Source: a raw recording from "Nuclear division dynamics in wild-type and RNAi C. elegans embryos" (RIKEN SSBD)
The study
A collection of 3D time-lapse DIC recordings of early C. elegans embryos, either wild type (N2) or with one gene silenced by RNAi, made to measure nuclear division dynamics.

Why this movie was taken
It is one recording of many, one of two listed here for RNAi of T26G10.1; wild-type recordings are in the same set. The record does not say what the gene does, and nobody chose this recording for what it shows, so it may be uneventful. It is label-free DIC: no fluorescent marker, and grey levels reflect optical relief, not the amount of any molecule. The six panels are six focal planes of the same embryo, 3.5 µm apart, in reading order, so a nucleus can pass from one panel to the next. Anterior is not marked. 0.158 µm per pixel; 178 frames, 40 s apart, 0 to 118.0 min. Time zero is the start of recording; time since fertilisation is not recorded. Frames were shrunk and each divided by its median brightness, so overall brightness cannot be compared over time. 26 missing frames are black; these are gaps, not events.

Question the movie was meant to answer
When and where do nuclei divide in an early embryo with T26G10.1 silenced?

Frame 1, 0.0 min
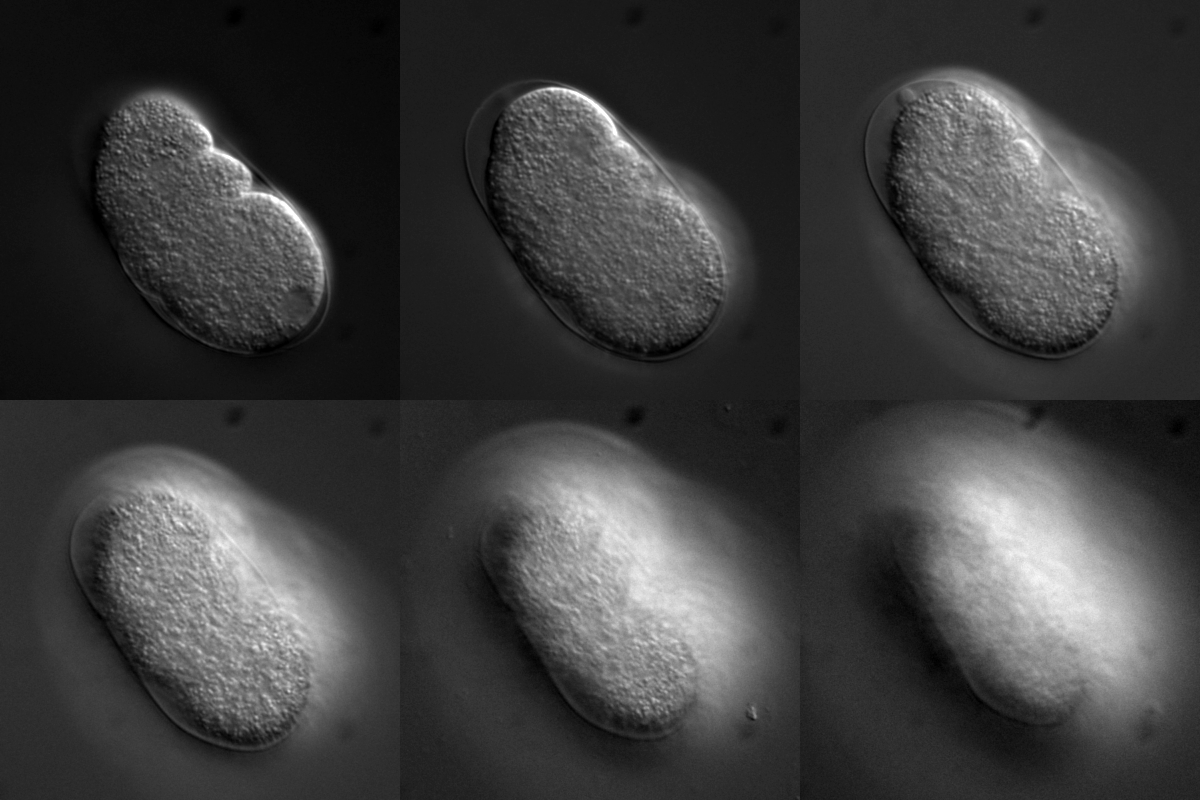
This is a *C. elegans* zygote inside its eggshell, still one cell. Its yolk- and granule-packed cytoplasm looks rough in DIC, whereas nuclei exclude granules and appear as smooth discs. Normally, after meiosis, the sperm's centrosomes prompt actomyosin to flow toward the future anterior. PAR proteins then polarise the cortex, the maternal and paternal pronuclei meet, and a posteriorly displaced spindle divides the zygote into a larger AB and a smaller P1. Their descendants divide on lineage-specific clocks, AB before P1. Silencing T26G10.1, which by sequence probably encodes a DDX47-like DEAD-box RNA helicase involved in ribosomal RNA processing, tests whether that timing and geometry hold. Maternal product may mask early effects.

The zygote appears to be in its contractile phase, before the first mitosis. Its cortex folds into two sharp clefts along one flank in the shallowest plane, consistent with ruffling and pseudocleavage rather than cytokinesis, since no membrane crosses the cell and no spindle is visible. A small smooth area beside the rounded, unfolded pole is probably a pronucleus. If it is the sperm's, that pole is the future posterior and the end with the wider gap under the eggshell is anterior. I cannot identify the second pronucleus confidently, and nothing yet marks the embryo as abnormal.

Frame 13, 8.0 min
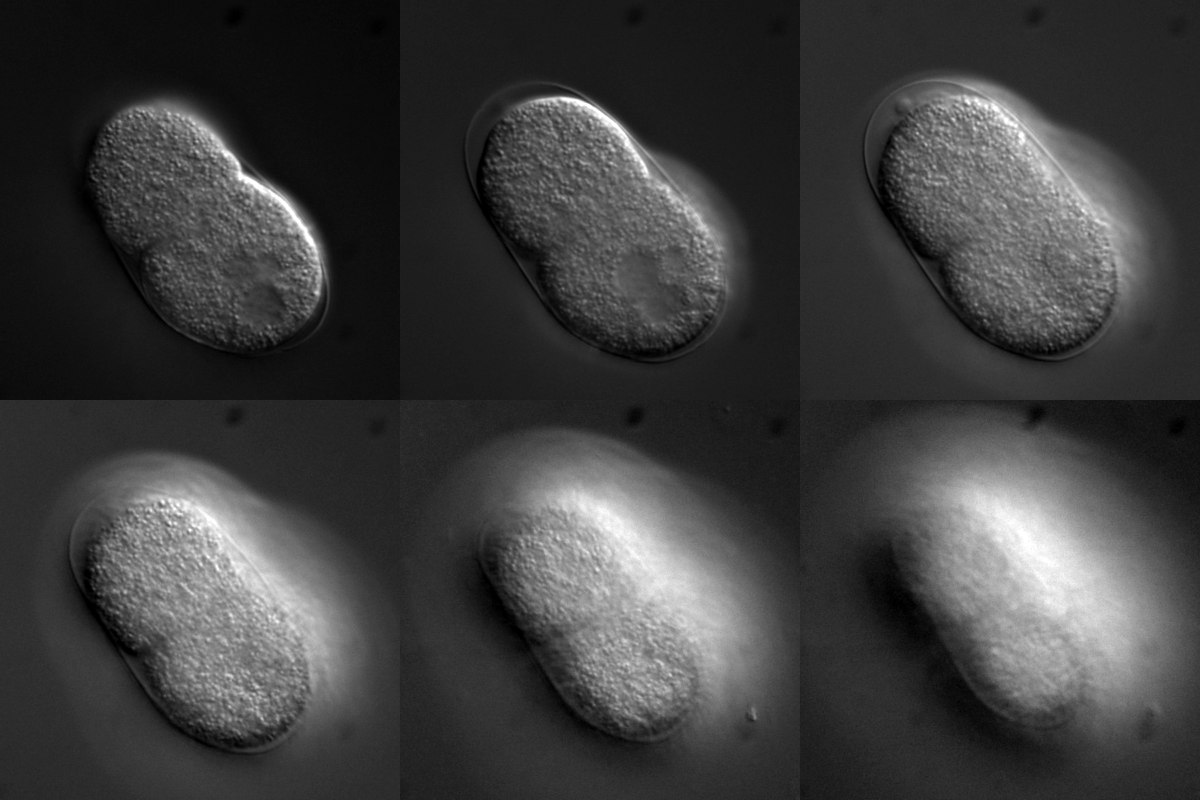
The two pronuclei have migrated together and now lie against each other in the future posterior half. The second, presumably maternal, pronucleus becomes clear in the opposite half by 1.3 min, crosses the cell's middle around 5.3 min and lies beside its partner by about 7 min. The paternal pronucleus moves only a short way in from its pole. This asymmetry supports the axis I proposed; a small body under the shell at the other pole, probably a polar body, agrees with it. In wild type, dynein carries the maternal pronucleus along microtubules from the sperm's centrosomes, so that machinery is probably working here.

A third, smaller granule-free body, roughly 3–4 µm across, sits against the flank of the pair by 7.3 min. Its place beside the pronuclear junction fits the clear zone around a centrosome, but a small extra pronucleus would look similar.

Meanwhile the cortex resolves its two clefts into one pseudocleavage constriction, indenting both flanks, its depth varying but still present at 8.0 min. The anterior cortex otherwise looks smoother, as expected when contractility becomes organised. The pronuclei have not yet centred, and no spindle is visible. Apart from the unexplained third body, nothing departs from wild-type order.

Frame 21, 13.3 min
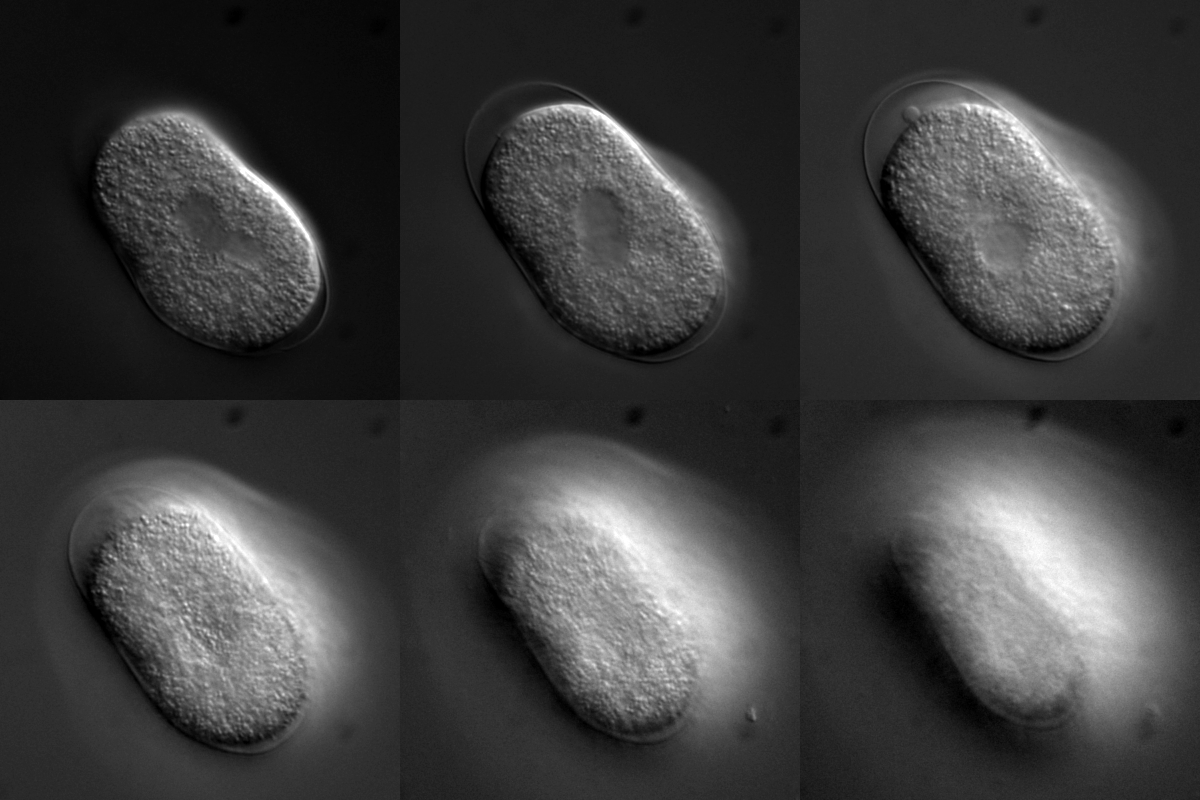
The joined pronuclei have moved as a unit from the future posterior half to the cell's middle and begun to turn, bringing the zygote into late prophase before its first division. They remain posterior through 10.0 min, shift by 11.3 min and are central by 13.3 min, having travelled about 11 µm. Through 12.0 min the two lie end to end along the embryo's long axis; by 13.3 min their common axis has swung about 20° off it in projection and tips through depth, one pronucleus shallower than the other, so their outlines span the three shallowest planes. In wild type, dynein pulls on astral microtubules to centre this complex and to turn it so that its two centrosomes, initially set across the cell, come onto the long axis. The turn of the pronuclei fits that rotation, although I cannot identify both centrosomes.

The smaller clear body stays beside the pair through about 12 min and then merges with the outline of the complex, so whether it is an aster or an extra pronucleus remains open.

The pseudocleavage furrow relaxes over the same period: still sharp on one flank at 10.0 min, it leaves only a shallow dip by 13.3 min, without dividing the cell. That fits the fading of actomyosin flow once polarity is established, and confirms this was not cytokinesis. The pronuclei still exclude granules and no spindle is evident, so the first division lies ahead, in normal order so far.

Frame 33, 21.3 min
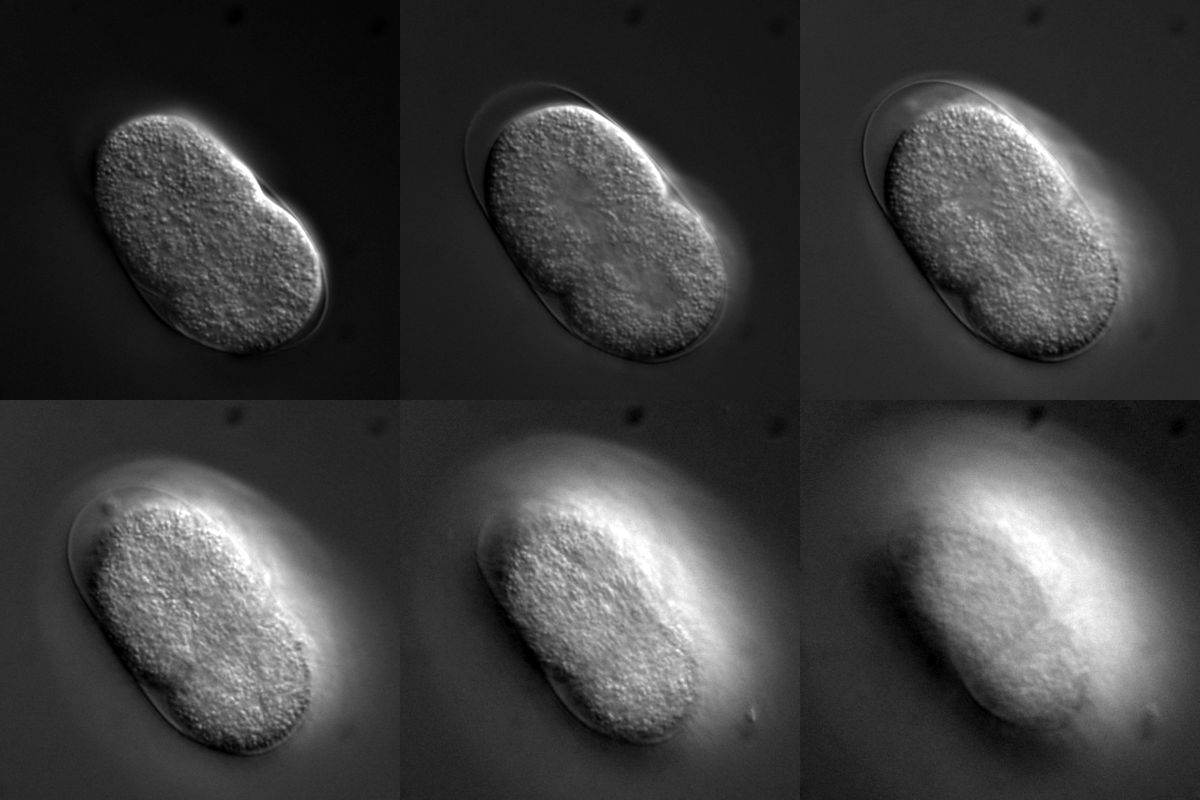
The zygote has gone through its first mitosis and is now starting cytokinesis. The paired pronuclei lose their crisp outlines by 16.0 min, and by 17.3 min only a diffuse central clearing remains, which fits nuclear envelope breakdown and spindle assembly. The clearing then extends along the long axis. By 20.0 min a smooth area lies well into the posterior half, and at 21.3 min another is visible in the anterior half. These are probably the separated spindle poles with their granule-free asters, since the chromosomes themselves cannot be resolved. Their alignment shows that the spindle reached the long axis, as the turn of the pronuclei predicted.

Cortical cleavage is fast: flanks nearly smooth at 20.0 min dip on both sides at 20.7 min and are sharply notched by 21.3 min. Spindle signals probably activate RhoA at the equator, assembling an actomyosin ring. The furrow lies slightly posterior to the cell's middle, predicting a larger AB than P1, as in wild type. The cell is not yet divided, and no mitotic defect can be seen, though DIC would not show misplaced chromosomes.

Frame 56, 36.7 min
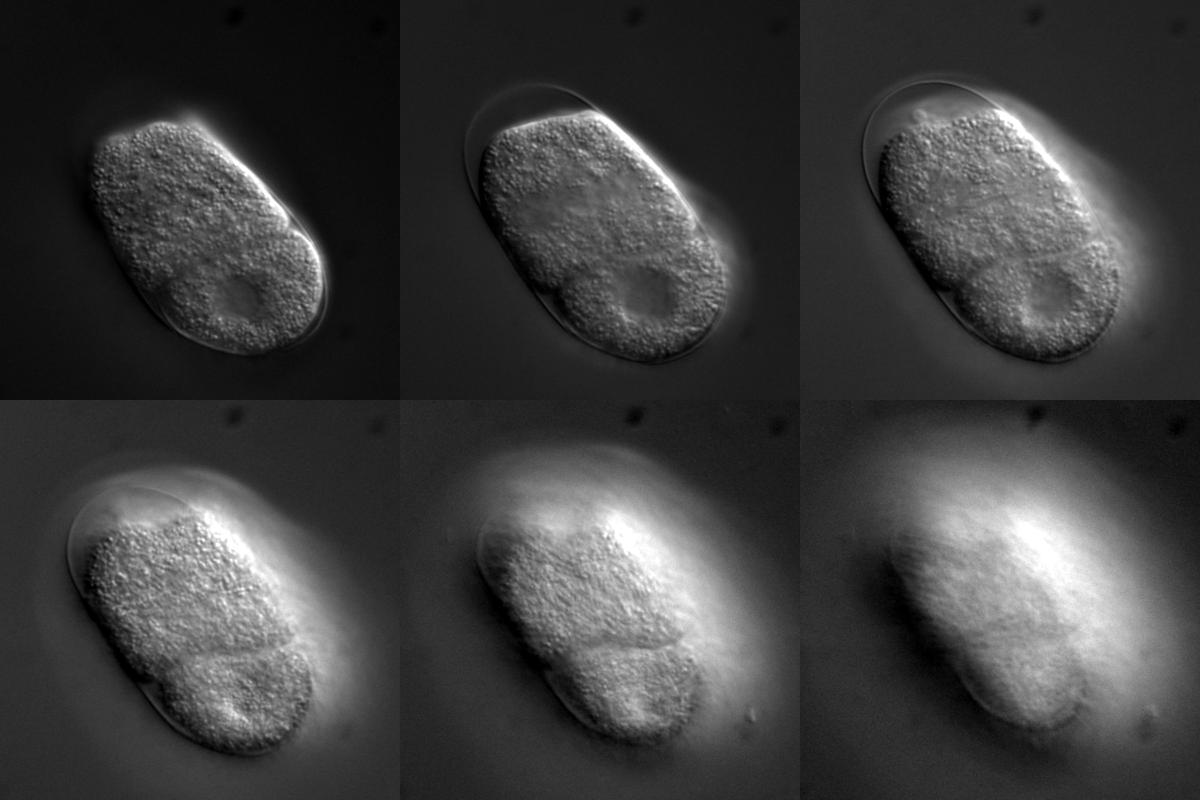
The zygote completes its first cleavage, and its daughters now follow different clocks: AB has entered mitosis while P1 has not. A membrane crosses the embryo by about 26 min, making AB larger than P1 as its posterior position predicted. Smooth nuclei reappear in both cells by 24.7 min and enlarge, consistent with envelope reassembly and nuclear import.

AB rebuilds one large nucleus, but P1 contains two rimmed, granule-free bodies, each about 5–6 µm across and clearly separate from about 27 to 32 min. These are probably two nuclei, since a centrosome's clear zone would not be expected to stay so sharp for so long. Normally lamina disassembly lets both parental chromosome sets rejoin in one nucleus (PMC7544505); here part of a set may have been enclosed separately. The two bodies come together and look like one disc by 36.7 min. A wild-type P1 from this set shows only one.

AB's nucleus blurs by 34.0 min and shrinks to a ragged clearing by 36.0 min. A granule-poor band then crosses the cell, probably a spindle set transversely, and AB's anterior surface flattens abruptly, as in a wild-type AB just before it furrows, probably as the anaphase spindle elongates.

In wild type, PAR-dependent differences in cell-cycle regulators such as PLK-1 and checkpoint activity delay P1. AB's lead suggests that this asymmetry survives.

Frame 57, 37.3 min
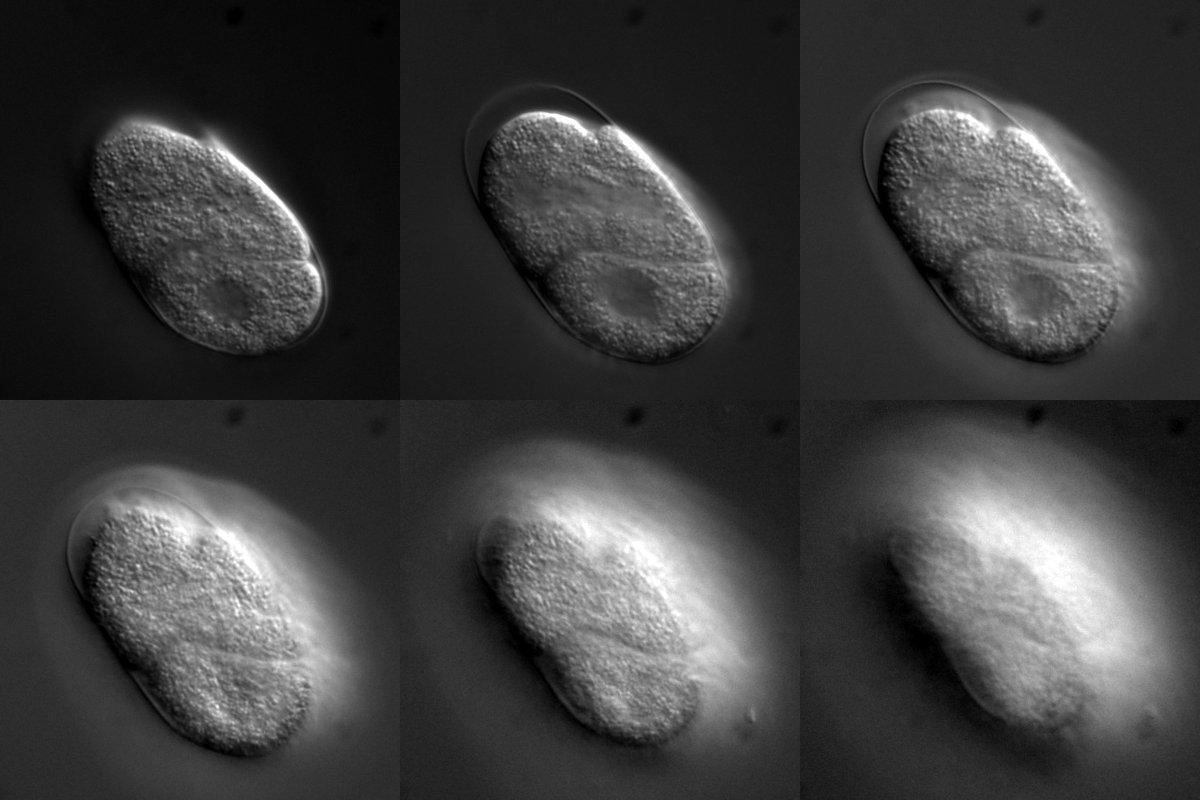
AB has begun cytokinesis while P1 still has an intact nucleus. Within one 40 s interval, AB's flattened anterior cortex rounds into two lobes separated by a sharp notch, which recurs through several focal planes and so is probably a true furrow rather than a local ruffle. The granule-poor band still crosses the cell and now looks streakier, consistent with an anaphase spindle lying transversely, as in wild-type AB. Its midzone and asters probably direct RhoA and actomyosin to the cortex between the poles. I see no matching indentation at the AB–P1 contact, so ingression looks one-sided so far.

The AB–P1 membrane becomes clearer and straighter, probably as AB's shape change presses on P1. AB's furrow appears about 16 min after the zygote's. In two wild-type recordings from this set the same interval is about 13 min, so this embryo is cycling more slowly, for which temperature is as likely a reason as the RNAi. P1's lag persists.

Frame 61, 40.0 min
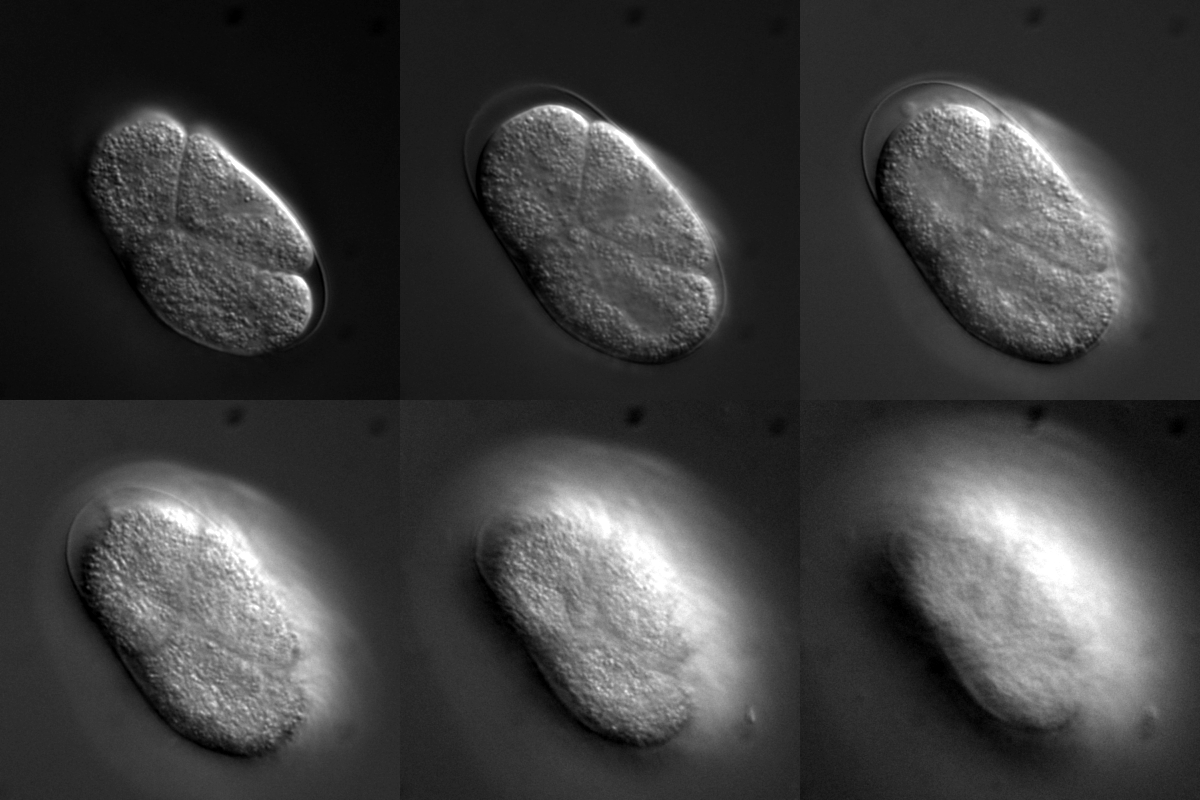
AB's furrow has cut from the anterior surface back toward P1, separating or nearly separating two daughters, while P1 has entered mitosis. The shallow notch is clearly deeper at 38.0 min, and by 39.3 min a membrane reaches the P1 contact, supporting one-sided ingression. In other *C. elegans* work, such furrows are driven by an actomyosin ring closing off-centre. Smooth patches in both AB daughters are probably asters or reforming nuclei, still without crisp envelopes.

The AB division also skews. One daughter keeps the anterior pole; the other slides posteriorly along one flank, tilting the P1 contact and deepening the cleft there. The sliding cell is probably the future ABp, so this would begin setting the dorsoventral axis, with help from the confining shell.

P1's nucleus still has an outline at 38.0 min, but only a diffuse clearing remains by 39.3 min, suggesting envelope breakdown. AB's nucleus had already blurred by 34.0 min, so P1 enters mitosis roughly 4 to 5 min after AB. The order is that of wild type; the size of the gap is better judged from the furrows. P1's spindle orientation is unresolved.

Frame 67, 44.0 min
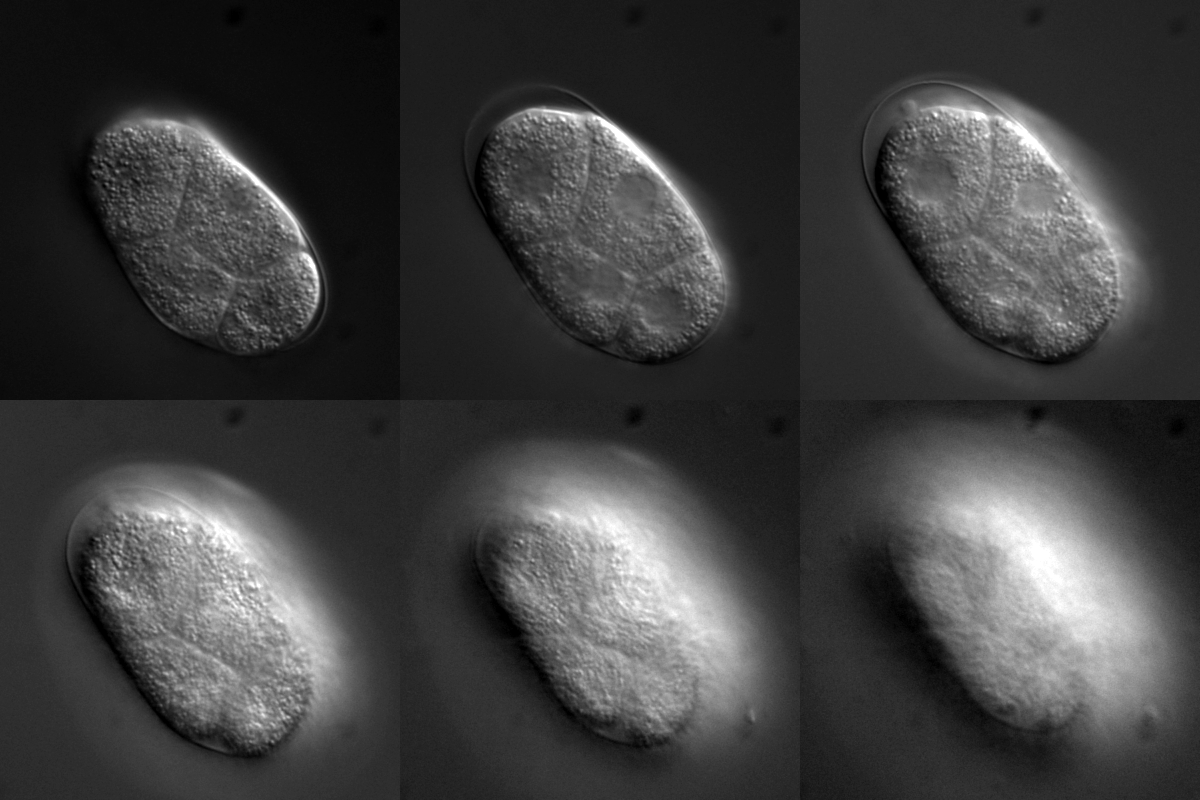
P1 divides, giving the four-cell embryo: ABa anterior, ABp along the presumptive dorsal flank, P2 posterior and EMS opposite ABp. P1's granule-poor zone lies elongated along the cell at 40.0 min, probably its spindle. The cortex indents on the ventral flank between 41.3 and 42.0 min, and a membrane separates EMS from P2 by 43.3 min. EMS looks somewhat larger than P2, as expected if PAR polarity displaced the spindle, though I cannot measure volumes. Judged by furrow onset, P1 lags AB by 4 to 4.7 min, against about 2 to 3 min in two wild-type recordings from the same set. The asymmetry of the clocks therefore persists but is probably widened here. P1's apparent double nucleus or a generally slower embryo could each contribute.

ABa and ABp re-enter interphase, their nuclei enlarging into distinct granule-free discs, while the clear areas in EMS and P2 are less sharply bounded, probably asters or younger nuclei. The clefts shallow as the cells press together, leaving ABp touching P2. In wild type, P2's Notch ligand uses that contact to distinguish ABp from ABa; signalling is invisible here.

